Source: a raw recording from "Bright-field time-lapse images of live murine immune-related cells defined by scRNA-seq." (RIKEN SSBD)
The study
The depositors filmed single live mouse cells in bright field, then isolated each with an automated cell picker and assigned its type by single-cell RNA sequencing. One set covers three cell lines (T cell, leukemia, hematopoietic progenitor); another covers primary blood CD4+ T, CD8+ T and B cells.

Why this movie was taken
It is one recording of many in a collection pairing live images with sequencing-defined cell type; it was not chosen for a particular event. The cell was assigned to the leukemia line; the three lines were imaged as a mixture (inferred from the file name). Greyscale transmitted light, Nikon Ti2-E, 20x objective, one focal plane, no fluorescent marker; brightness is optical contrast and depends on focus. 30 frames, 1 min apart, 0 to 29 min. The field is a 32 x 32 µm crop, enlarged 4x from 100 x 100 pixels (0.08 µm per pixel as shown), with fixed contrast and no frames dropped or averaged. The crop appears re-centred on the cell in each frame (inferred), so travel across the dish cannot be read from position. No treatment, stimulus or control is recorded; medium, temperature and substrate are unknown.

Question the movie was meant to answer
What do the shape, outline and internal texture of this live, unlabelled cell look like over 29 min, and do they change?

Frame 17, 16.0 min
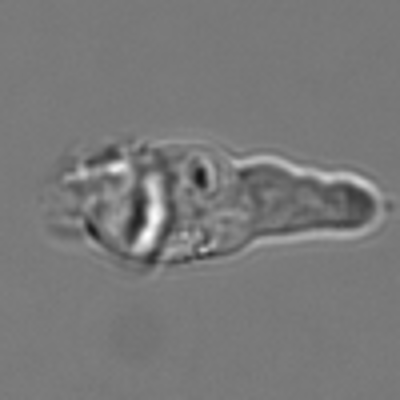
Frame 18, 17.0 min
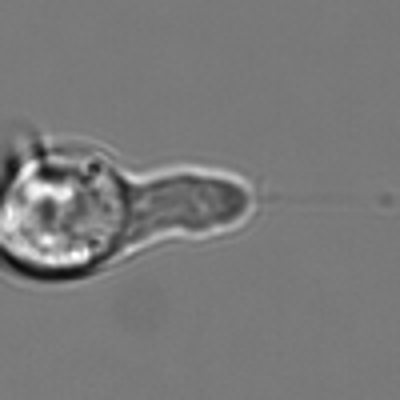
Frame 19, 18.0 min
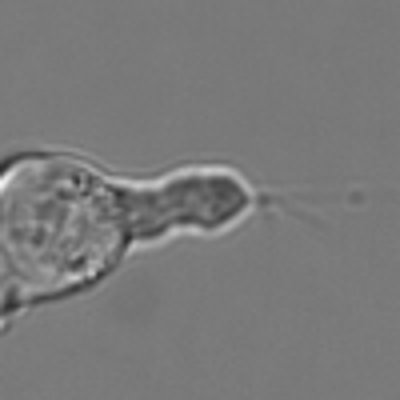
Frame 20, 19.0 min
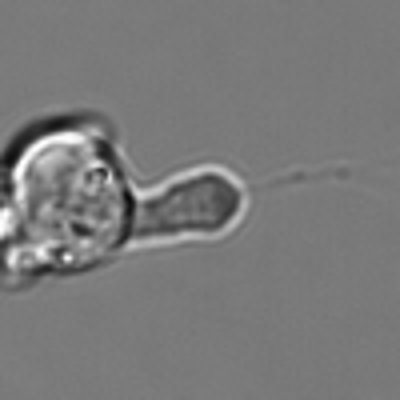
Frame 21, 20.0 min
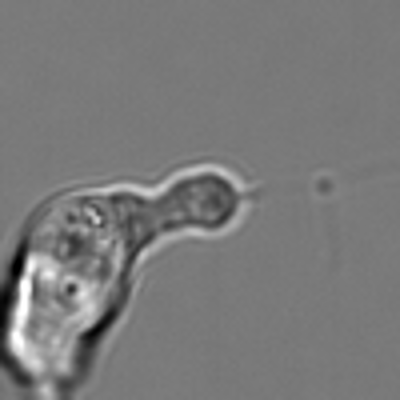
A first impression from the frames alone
Beads on the trailing thread change number and end up at the tail. Seen: a speck lies just beyond the tip at 16 min and about 10 µm away at 17 min. The thread carries two small swellings at 19 min and one speck at 20 min. The speck gets closer to the knob at 21 and 22 min, touches it at 23 min and is not seen at 24 min. Known: migrasomes grow on retraction fibres, and membrane tubes can form beads when tension falls. Inference: the cell may reel slack tubular membrane and a bead back into its rear, which would be retrieval, not release. Sliding debris, a bead leaving focus, or different beads at different times remain possible.

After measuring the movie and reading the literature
A thread bead ends at the cell's tail
In one film of one crawling mouse leukemia cell, a small dark bead on the thin trailing thread came to touch the cell's tail over about three minutes and was then no longer seen, but the film cannot show whether the cell took it back, whether it flattened into the thread, or whether it was the bead seen earlier.

What cannot be settled comes first. This is one event in one cell, without a membrane marker, at one frame a minute. Membrane identity and uptake could not be tested. Bead continuity was tested and came out against the claim: the far bead's last known place was outside the 19-min crop, and gaps are not monotonic. Only 20-23 min is a plausible single track.

Seen: a crawling leukemia cell trails one or two thin threads from a dark tail knob, and small dark swellings appear on them at 16-23 min. At 16-22 min they score 13-27 SD against about 3-6 SD in other frames, apart from one thickening at 0 min. Two specks are present at 18 and 19 min, and a side branch hangs from the bead at 20 min.

The crop follows the cell and could by itself create apparent motion. Camera-fixed background gave the crop offset; a blurred disc stayed within about 1 um at 15-18 and 22-23 min. Masking the beads left the seven consecutive links from 17 to 24 min unchanged to about a pixel, although 21-22 min is weaker and several longer links failed; round cells in three other movies bound stage error near 1 um per minute. Corrected, the tail moved about 10 um from 16 to 17 min while the bead moved 1.9 um, so thread was paid out. From 20 to 23 min the bead travelled 16.5 um with a tail that moved about 15 um, while the gap closed from 5.8 um to contact. It moved with the tail rather than being drawn to a resting one. The thread was bent at 21-22 min and nearly straight at 23 min; slack on arrival is unsupported, slack earlier is possible.

After 23 min no bead is found on the visible thread. A half-strength pasted bead would score 11-18 SD, a quarter-strength one sometimes only 4, and the zone beside the knob is unchecked. Merging, flattening, hiding and a sliding fork remain open, as does debris.

Five other movies show no such event, but no opened cell has a comparable thread.

The record does not mention threads or beads. The nearest paper opened, PMC9950420, shows fibre swellings that form and shrink back. At most, bead approach and contact in this cell is left as new, and it is best regarded as an ordinary kind of fibre swelling. Fast membrane-dye imaging in depth would decide.

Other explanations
Fates of the bead at 23 min, with rough probabilities:
1) Merged into the tail: about 35%. For: gap closes to contact, nothing on the thread after. Against: uptake not seen.
2) Flattened into the tube without uptake: about 20%. For: thread straightens; shrinking swellings are published (PMC9950420). Against: peak contrast did not fall until the bead overlapped the tail halo.
3) Still there, hidden by the knob or halo, out of focus, or too faint: about 30%. For: the 1.6 um next to the outline is unchecked and a quarter-strength bead can score only 4 SD. Against: nothing for five frames.
4) Sliding fork of two threads zipping together: about 15%. For: side branch at 20 min, two threads at 18 and 24-25 min. Against: a dense round spot, stronger than faint lines crossing.
Separate questions: debris rather than membrane, about 15-20% (no marker; but it lies on the thread and more than one swelling appears). At least one identity switch between 17 and 20 min, about 60%. Noise, compression or crop artefact for the specks, under 2%; crop motion does affect any reading of positions, hence the correction.

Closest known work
PMC9950420 (opened, passages): nearest. Live imaging of retraction fibres in NRK cells shows swellings that form and 'shrink back' or dissipate, and others stabilised by tetraspanin 4. Same: transient swellings on trailing fibres. Different: fluorescence, adherent cells; no bead moving with and reaching the tail in the passages read. Left as new: at most that approach and contact, seen once, unlabelled, in a leukemia-line cell.
PMC11473597 (opened, passages): review; migrasomes at tips or intersections of fibres, beads-on-a-string retractosomes, immune cells; fates listed are rupture, release and uptake by other cells. Return to the mother cell not in passages read.
PMC7617726 (opened, passages): membrane-tube pearling produces swellings when tension rises in a biomimetic assay.
PMC7018976 (not opened): beaded nanotube shapes. PMC8230032 and PMC4928115 (not opened): long neutrophil tethers under flow. PMC12887596 (not opened): migrasomes in Dictyostelium.

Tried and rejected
Crop positions as dish positions: rejected; offsets recovered from background, checked with the disc, with beads masked, and for stage error in three round-cell movies. The first offset attempt gave inconsistent 18-20 min links; thread masking resolved them. Single bead from 16 to 23 min: not provable. Fusion from summed contrast: only suggestive. First spot detector gave false hits at the outline and was replaced. Automatic tip failed at 16 min and was read by eye. The first submission labelled disc frames as minutes; corrected here (15-18, 22, 23 min).

